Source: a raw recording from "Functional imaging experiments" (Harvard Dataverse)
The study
The authors image one type of mushroom body output neuron (MBON03, MBON04 or MBON22) in each of 27 tethered Drosophila, over five 5-minute trials labelled alone, before, during, after-1h and after-2h. In some flies a second, freely moving fly is introduced. Housing and social condition are inferred from file labels.

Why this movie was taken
It is one recording of many, not chosen for what it shows. This single-housed adult female (label "iso-alone") was never given a second fly; this is epoch 4 of 5, 1 h after epoch 3. The fly is head-fixed on an air-supported ball; walking is not shown and there is no timed stimulus. MBON04 (MBON-beta'2mp-bilateral) neurites are imaged by two-photon in a single plane. Top, green: GCaMP6s (calcium). Middle: GCaMP6s dF/F, black (0 or less) to pale yellow (2 or more), relative to each pixel's 20th percentile in this movie. Bottom, magenta: tdTomato, calcium-insensitive. 300 frames, 1.00 s apart, each the mean of 8 raw frames; 0.311 µm/pixel; orientation unknown. Aligned on tdTomato and smoothed; edges may be filled by reflection. Focal drift, deformation and bleaching are uncorrected, so changes shared with tdTomato may not be calcium. Brightness is not comparable between movies. The authors excluded the first minute because scan onset appeared to affect fluorescence.

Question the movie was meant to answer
Does calcium in MBON04 neurites change over 5 minutes in a fly kept alone, and if so where, when, and independently of tdTomato?

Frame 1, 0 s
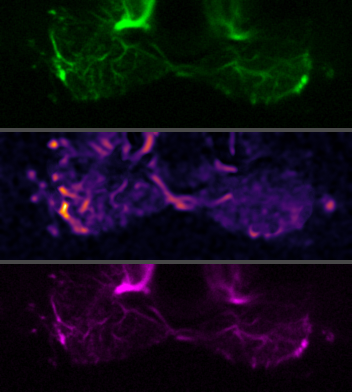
MBON04 is a mushroom body output neuron. From other work, it is glutamatergic and reads Kenyon cell input in the β'2mp compartment, where dopamine can adjust the strength of those synapses, and its output helps bias approach or avoidance. Here the labelled neurites form two branched arbors, one per hemisphere, joined by thin processes crossing the midline, with thick, bright neurites above each arbor. A single plane cannot separate dendrites from axons. Spiking and synaptic input should raise GCaMP6s, which decays over roughly a second or more, so brief events will blur together; tdTomato marks the same membrane without reporting calcium. With no partner fly and no timed stimulus, the recording probes ongoing activity, which could follow internal state or unseen walking.

At scan onset, the neuron shows uneven GCaMP6s elevation above its own low baseline. dF/F is highest along the outer edge of one arbor, moderate in the midline processes and weak and diffuse across most of the opposite arbor. This could be real local calcium, but tdTomato outlines the same branches, and a slight focus difference or the known scan-onset effect could also raise thin neurites. One frame cannot decide; tdTomato over the coming seconds will help.

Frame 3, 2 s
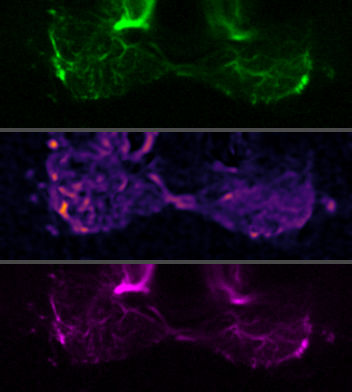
MBON04's GCaMP6s elevation becomes more evenly spread over these two seconds. The strongest spots along the outer edge of the first arbor fade, as do the midline processes. The fine mesh of both arbors rises only for the first second; by 2 s the first arbor's mesh is back at or slightly below its starting level, while the opposite arbor stays slightly brighter and diffuse. A brief, weak rise on both sides would fit modest Kenyon cell drive, or spiking that reaches all of the bilateral cell's branches, and the fading spots could be GCaMP6s decaying after earlier activity.

The tdTomato argues for caution: in the first arbor, different fine twigs and puncta come into view, and the branch pattern shifts in the same places. The tissue has therefore probably moved slightly through the focal plane, which would lower some neurites and raise others without any calcium change. This strengthens the earlier doubt about the edge spots. The small, broad rise could still include calcium, but it is not separable from movement or the scan-onset effect here.

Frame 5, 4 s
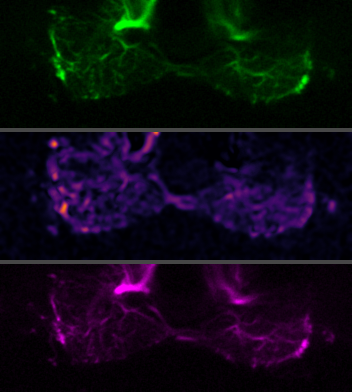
MBON04's GCaMP6s is easing down across both arbors and the midline processes. Over two seconds the fine mesh dims in each hemisphere, and the crossing neurites lose much of their elevation in step. tdTomato keeps nearly the same branches at similar brightness, so focal movement explains this decline less well than it explained the earlier change.

A bilateral cell that fires less, or receives less Kenyon cell drive, should lose calcium throughout its connected branches, and a fall over a couple of seconds is compatible with GCaMP6s decay. That reading is tentative, because a scan-onset effect specific to GCaMP6s could look the same.

The decline is not uniform. A few hot spots on the first arbor's outer edge hold their place and most of their brightness, and the opposite arbor's outer rim rises slightly. These could be local calcium, but they are small and lie where neurites are dense, so slight residual movement remains possible.

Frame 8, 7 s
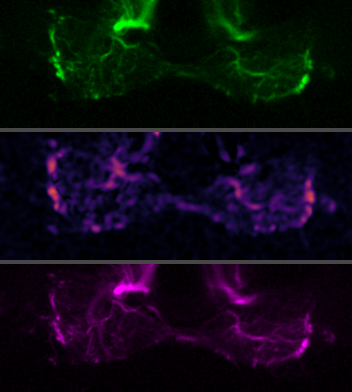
MBON04's GCaMP6s keeps falling in the fine mesh of both arbors and in the midline processes, while elevation gathers along thicker branches and the outer edges. The midline decline is the better candidate for falling calcium: the tdTomato-labelled crossing segment stays visible at similar brightness while GCaMP6s there weakens. Lower spiking or Kenyon cell drive, with GCaMP6s decaying, would fit, though a scan-onset effect remains possible.

The gains look mostly like a changing optical section. In the first arbor, a branch junction rises steadily in dF/F over three seconds as tdTomato shows branches there coming into view; the opposite arbor's main branch also sharpens in both markers. This slow drift probably brings main neurites into focus and takes some twigs out, so part of the mesh decline could be movement too.

The edge hot spots I earlier thought might be local calcium now look doubtful, because the strongest ones fade while neighbours along the same edge brighten.

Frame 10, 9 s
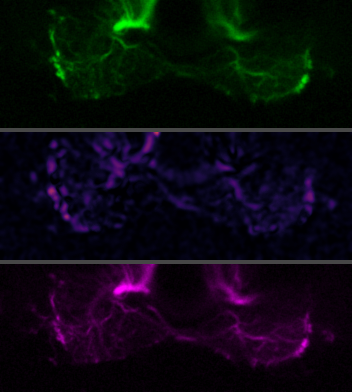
MBON04's GCaMP6s elevation holds nearly steady for one second, then drops abruptly across both arbors in the next, and almost all of this step is tissue movement. The main branch of the opposite arbor, the first arbor's twigs and the thick neurites above them all lose sharpness in tdTomato at the same moment, as expected if the brain moved during that averaged second. A faint dF/F haze also appears between the arbors, where tdTomato shows no distinct neurite but its diffuse glow rises equally. It is therefore displaced or out-of-focus light over a low baseline rather than new calcium. A movement by the fly could cause this, though behaviour is not visible.

Little extra fall lies underneath this step: in the crossing neurites and in both meshes GCaMP6s drops by nearly the same proportion as tdTomato. The better evidence for falling calcium is the slow decline over the preceding seconds, when GCaMP6s in the fine mesh of both hemispheres fell while tdTomato changed much less. Reduced spiking or Kenyon cell drive would fit. However, the same fly's other four trials show a similar fall of GCaMP6s relative to tdTomato within their first ten seconds or so, so the scan-onset effect is the likelier cause.

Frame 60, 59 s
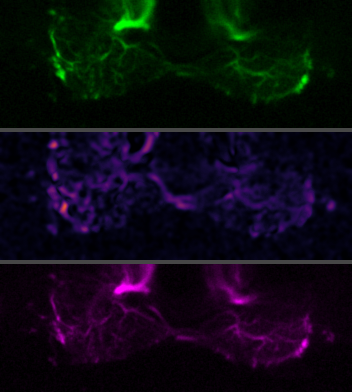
MBON04 probably raises its calcium twice in these 50 seconds, at about 41-48 s and 55-58 s, and is easing back at 59 s. In the crossing neurites GCaMP6s climbs about 40% relative to tdTomato at each peak, and at about 56-57 s the fine mesh of both arbors also rises by 15-20% while tdTomato there stays nearly level. A shared rise on both sides fits a bilateral cell receiving more Kenyon cell drive or spiking more, although this minute was excluded by the authors.

Movement still dominates the largest swings. About three seconds before 59 s, the first arbor's junction and both outer rims flare in dF/F, then fade as tdTomato gains and loses the same branches.

The brain also makes a series of larger excursions through the focal plane, at about 10-12, 17-19, 28-30, 39-40 and 49-50 s. Each time both arbors lose their main branches in both markers and a neurite arch appears across the midline, faint at first and clearest at 49 s. Most last two to four seconds and come about every 10 s, so a rhythmic body process is more likely than isolated jerks. Heart, gut or proboscis movements could drive it; none is visible here.

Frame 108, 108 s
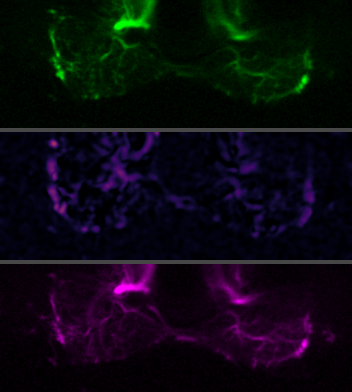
MBON04 now sits at a lower GCaMP6s level than at 59 s, a fair candidate for a real fall in calcium. Relative to tdTomato, the crossing neurites are down by about a quarter and the fine mesh of both arbors by about a tenth, while tdTomato keeps a similar branch pattern. The fall is not smooth: GCaMP6s rises again at about 74-78 s in the crossing neurites and both meshes, then declines. Weaker Kenyon cell drive or less spiking would fit. Bleaching or the end of the scan-onset effect explains a rebound poorly, though either could add to the decline.

The larger swings are the brain's rhythmic displacement. Excursions at about 69-71, 87-88, 95-97 and 106-107 s, with a smaller one near 78 s, dim both arbors in both markers. The fuller ones bring the midline arch into view. Between them the tissue rests for several seconds at a depth that shows the first arbor's branch junction and both outer rims, as at 101-104 s, and these flare together in dF/F with tdTomato. Their flares are therefore not calcium. The rhythm of roughly 8-10 s suggests an internal pump such as the heart, gut or proboscis, but the cause is unseen.

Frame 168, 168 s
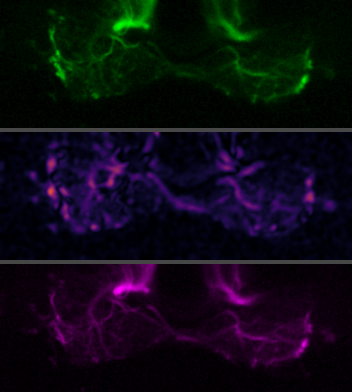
MBON04 raises its calcium in this interval, the clearest change so far that tdTomato does not share. GCaMP6s stays low until about 133 s, climbs over the next seconds, jumps at 143 s, eases by 155 s and peaks at 160-161 s. At that peak the crossing neurites carry about 80% more GCaMP6s than at 108 s, and the fine mesh of both arbors about 30% more, while tdTomato in the same places changes by only a few percent. The steps at 143 and 160 s each take about a second and decay over several, as GCaMP6s would after a burst of spiking or Kenyon cell drive. The crossing segment stays elevated through 167 s, even as the section changes.

The brain's rhythmic excursions first grow larger. At 113-115 and 123-125 s the midline arch stands out strongly in both markers, and a weaker excursion follows at 132-134 s. The rhythm then stops: from about 135 to 167 s the tissue makes only small shifts. The first arbor's looped branches, both outer rims and the opposite main branch flare at 161-162 s, dip at 163 s and flare again by 165 s, largely with tdTomato. The drop at 168 s is too abrupt for GCaMP6s decay alone, and tdTomato softens with it.

This recovery makes bleaching or a fading scan-onset effect a weaker explanation for the low level at 108 s.

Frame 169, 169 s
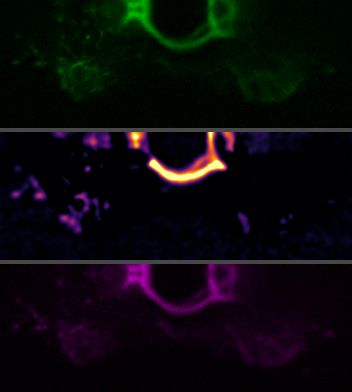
MBON04's brain tissue jumps abruptly in depth within about a second, so this is not a calcium event. A thick neurite bundle now arches across the midline, joining the thick neurites above the two arbors. It appears in tdTomato as clearly as in GCaMP6s, and a calcium rise could not create tdTomato structure. Its saturated dF/F arises because the baseline there came from a nearly dark gap between the hemispheres.

The arch is probably a commissure carrying neurites of the bilateral cells between hemispheres, outside the section except during such excursions. It has come into view many times already, most strongly at 114-115 and 124 s. This displacement is the largest yet, and it ends a quiet spell of about 34 seconds. Both arbors shrink to faint patches and lose their main branches in both markers, so their collapse in dF/F is not silencing. The arch is sharp despite averaging, so the brain probably stayed displaced for most of the second. A strong proboscis, gut or leg movement, or a return of the earlier rhythm, could do this, though none is visible.

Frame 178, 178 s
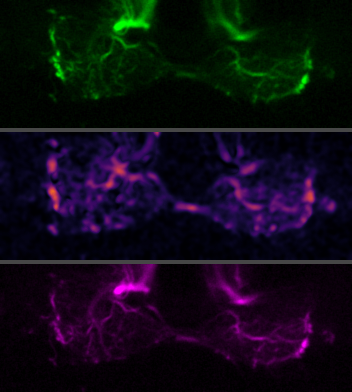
MBON04 probably regains by the end of this interval much of the calcium it carried before the large displacement. By 171 s the arch has left the section and both arbors are regaining their main branches in tdTomato, so the jump was brief and reversible, and the arbors' collapse in dF/F was indeed not silencing.

The tissue then alternates between its two familiar depths, one at 171 and 174-176 s, the other at 172-173 and 177-178 s. Comparing like with like is more informative. Between 173 and 178 s the crossing segment gains almost 50% in GCaMP6s while its tdTomato rises by only about 7%. The mesh of both arbors also rises slightly, by 6-11%, with almost no change in tdTomato. The first arbor's star-shaped junction brightens equally in both markers, so its rise is movement. The crossing segment is also higher at 175 than at 171 s, by about twice the gain in tdTomato. A rise shared across the midline and both hemispheres over several seconds would fit more spiking or Kenyon cell drive, and it returns the crossing segment close to its level at 165-167 s. Small residual depth differences could contribute.

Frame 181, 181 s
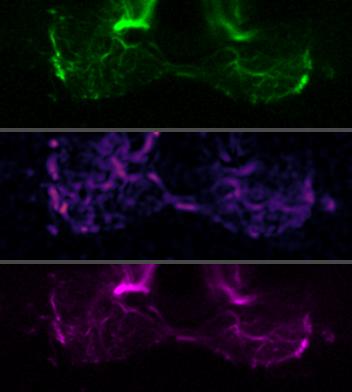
MBON04's calcium probably eases a little over these three seconds without losing all of the rise seen by 178 s. The best evidence is the crossing segment, where GCaMP6s holds for a second and then falls, ending about 14% lower while tdTomato loses only about 4%, so loss of focus explains this poorly. Even so, it remains well above its level at 173 s. The opposite arbor's mesh stays raised through 179-180 s and is lower by 181 s; the first arbor's mesh hardly changes. A fall over a few seconds is compatible with GCaMP6s decay after spiking or Kenyon cell drive lessens.

The larger losses in the first arbor are movement. Its star-shaped junction and outer edge weaken at 179 s, partly recover at 180 s, then weaken again, and tdTomato follows the same sequence. By 181 s a second thin process shows beside the crossing segment in both markers, so the section has shifted slightly. The new spot low on that outer edge is therefore more likely a neurite coming into view than local calcium entry.

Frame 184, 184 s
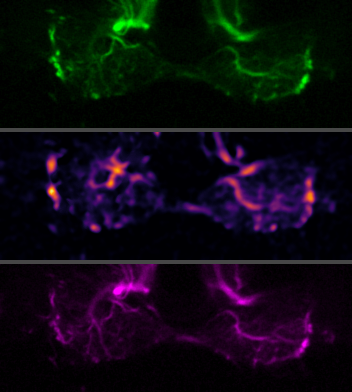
MBON04's brain tissue is moving back to the other of its two familiar depths, and this explains most of the apparent calcium rise. From 181 to 183 s, the first arbor's star-shaped junction, both outer rims and the opposite main branch brighten in GCaMP6s dF/F. Over the same seconds, tdTomato shows a thick, forked branch re-emerging in the first arbor and the opposite main branch and the thick neurite above it sharpening. The second process beside the crossing segment fades in both markers, so its loss is also a change of section. The shift over about two seconds suggests slow settling, perhaps driven by unseen gut or muscle movement.

The forked branch is prominent in tdTomato and much fainter in GCaMP6s, but it does report calcium. Relative to tdTomato its GCaMP6s is now nearly double that at 100-104 s, in step with the crossing neurites. It probably belongs to the same cells, with a low resting signal.

Between 183 and 184 s dF/F falls in the junction, rims and opposite main branch, but tdTomato falls there by the same few percent, so this small drop is movement rather than calcium. The crossing neurites and both meshes stay raised relative to tdTomato, as if drive has not yet lapsed.

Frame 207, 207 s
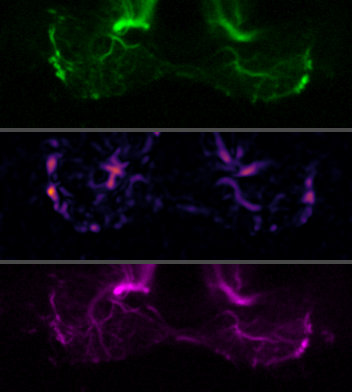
MBON04 carries less calcium in its fine neurites than at 184 s, and the fall comes over a few seconds rather than gradually. GCaMP6s in the crossing segment stays high relative to tdTomato through 188 s. The brain then makes an excursion at 189-190 s, and when the tissue returns at 191-192 s the crossing segment and the mesh of both arbors are already lower. At 201 s tdTomato again shows the forked branch, the opposite main branch and a similarly bright crossing segment, yet GCaMP6s is down by about a quarter in the crossing segment and a tenth or more in the meshes. They stay below their 184 s level through 206 s. Reduced Kenyon cell drive or spiking would fit; a drop this quick argues against bleaching, though small depth differences could contribute.

The first arbor's junction, both outer rims and the thick opposite neurites behave differently. They are weak at 189-190 and 197-200 s, return at 201 s, peak near 205 s and drop by 207 s. tdTomato follows the same course, losing and regaining the forked branch, so this is the brain's displacement rhythm, which has resumed. These peaks therefore do not argue against a lower calcium level in the mesh.

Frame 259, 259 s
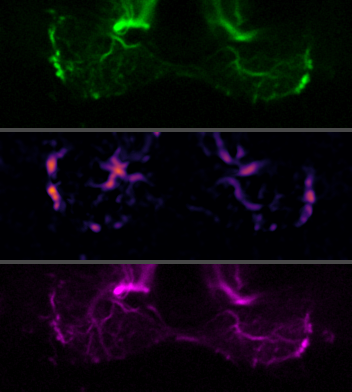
MBON04's calcium stays low and nearly flat, while the brain's displacement rhythm runs through this interval. Excursions come about every 9-11 s, near 209, 218, 229, 238, 247 and 255-257 s. In each, both arbors lose their main branches in both markers and the midline arch appears, faintly at 209 s and most clearly at 247 s. At 255-257 s it lasts through 257 s, with a transitional section at 258 s; most other excursions last about as long. Such regularity suits a repeating process such as heart, gut or proboscis activity better than a single sustained posture, though none is visible.

At 259 s GCaMP6s in the crossing segment is lower than at 253 s, and slightly lower in both meshes, but 253-254 s was a small local high. Over the preceding seconds the crossing segment varied by about as much, and the forked branch is slightly softer in tdTomato, so incomplete return to the same depth could explain the rest. Compared with 207 s only small declines remain in the crossing segment and the meshes. Less Kenyon cell drive or some bleaching could do this. Calcium is not raised on return from any of these excursions, so the displacement alone does not drive this neuron.

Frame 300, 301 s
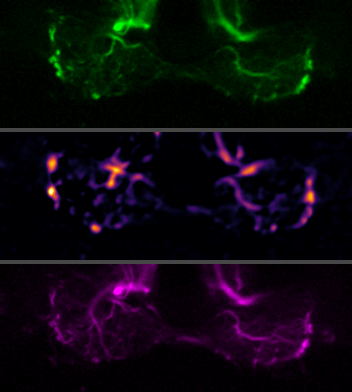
MBON04 ends the trial with no clear lasting change in calcium across four more brain excursions, near 267, 275, 285 and 295 s. In the last, at 295-296 s, both arbors lose their main branches in both markers and the midline arch returns, though far fainter than its saturated form at 169 s, so the tissue probably stops short of that depth. It is on its way back by 298 s. The junction, outer rims and opposite main branch then regain GCaMP6s through 300 s as tdTomato regains the thick forked branch. Levels at 300-301 s match those at 292-293 s to within the usual flicker, suggesting that Kenyon cell drive or spiking is little altered across the movement.

The tissue at 299 s resembles 259 s, each just after a transitional section, which supports incomplete return to depth as a cause of the small dip there.

Small dips in the junction and opposite main branch at 294 and 301 s are matched by tdTomato and are therefore movement. This last stretch is quiet: the crossing neurites and both meshes stay at the low level reached after about 190 s, well below the raised calcium of roughly 135-188 s.

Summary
MBON04 reads Kenyon cells in β'2mp and, from other work, sends bilateral glutamatergic output that biases approach or avoidance. Here its arbors lay in a brain that was displaced through the focal plane about every 8-11 s. Each full excursion lasted a few seconds, dimmed both arbors in tdTomato and GCaMP6s, and brought a midline arch of neurites into view. This happened more than twenty times, from 10 s to the end; the arch was strongest at 114-115, 124 and 169 s. The rhythm was irregular near 40-60 s and stopped from about 135 to 167 s. A forked branch came into the section in most resting phases, and more strongly late in the trial.

Against this motion, GCaMP6s in fine neurites changed where tdTomato did not: raised at scan onset, at about 41-48, 55-58 and 74-78 s, then from about 134 to 188 s with peaks at 143 and 160-161 s, a dip near 155 s and another around 173 s. It fell within a few seconds around 189-191 s and stayed low.

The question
Yes, with limits. The largest dF/F swings, in the junction, outer rims and opposite main branch, mostly follow tdTomato and are movement. The crossing neurites and the fine mesh of both arbors give independent evidence of calcium. At 160-161 s the crossing neurites carry about 80% more GCaMP6s than at 108 s, and the meshes about 30% more, at nearly constant tdTomato. Relative to tdTomato, the two arbors and the crossing neurites rise and fall together after the first minute (correlations 0.85-0.91), as expected of bilateral cells. Depth, judged from tdTomato, accounts for only about a third of these changes. Bleaching cannot explain the mid-trial rise or the quick later fall. The onset elevation recurs in all five trials of this fly and is probably a scan-onset effect. Nothing here can be attributed to isolation, and one fly without tracked behaviour cannot say what drove the calcium.

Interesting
1. The brain moves like a slow pump. Flies alternate forward and backward heartbeats (PMC12965717), and such reversal could shift the brain by changing haemolymph pressure; crop, gut or proboscis contractions are alternatives. The rhythm is clear here and in the trial an hour later, but not in the fly's three earlier trials, so it may develop with time on the rig. Its cause is a guess. Image heart, abdomen and proboscis alongside fast brain volumes.

2. Calcium tends to be high when the rhythm is weak or paused, here and, more weakly, in the later trial. One internal state, such as arousal or walking, might alter both. Depth differs in the pause, but calcium was also high at 183-188 s at the usual resting depth. Volumetric imaging with ball tracking, and a calcium-insensitive green control, would test it.

3. The forked branch is prominent in tdTomato but faint in GCaMP6s. Its GCaMP6s relative to tdTomato still roughly doubles between 100-104 and 161-168 s, in step with the crossing neurites, and in an earlier trial it is plainly visible. It is therefore probably MBON04 with a low resting signal rather than an unresponsive cell. Single-cell labelling and anti-GFP staining would show whether it holds less calcium or less indicator.

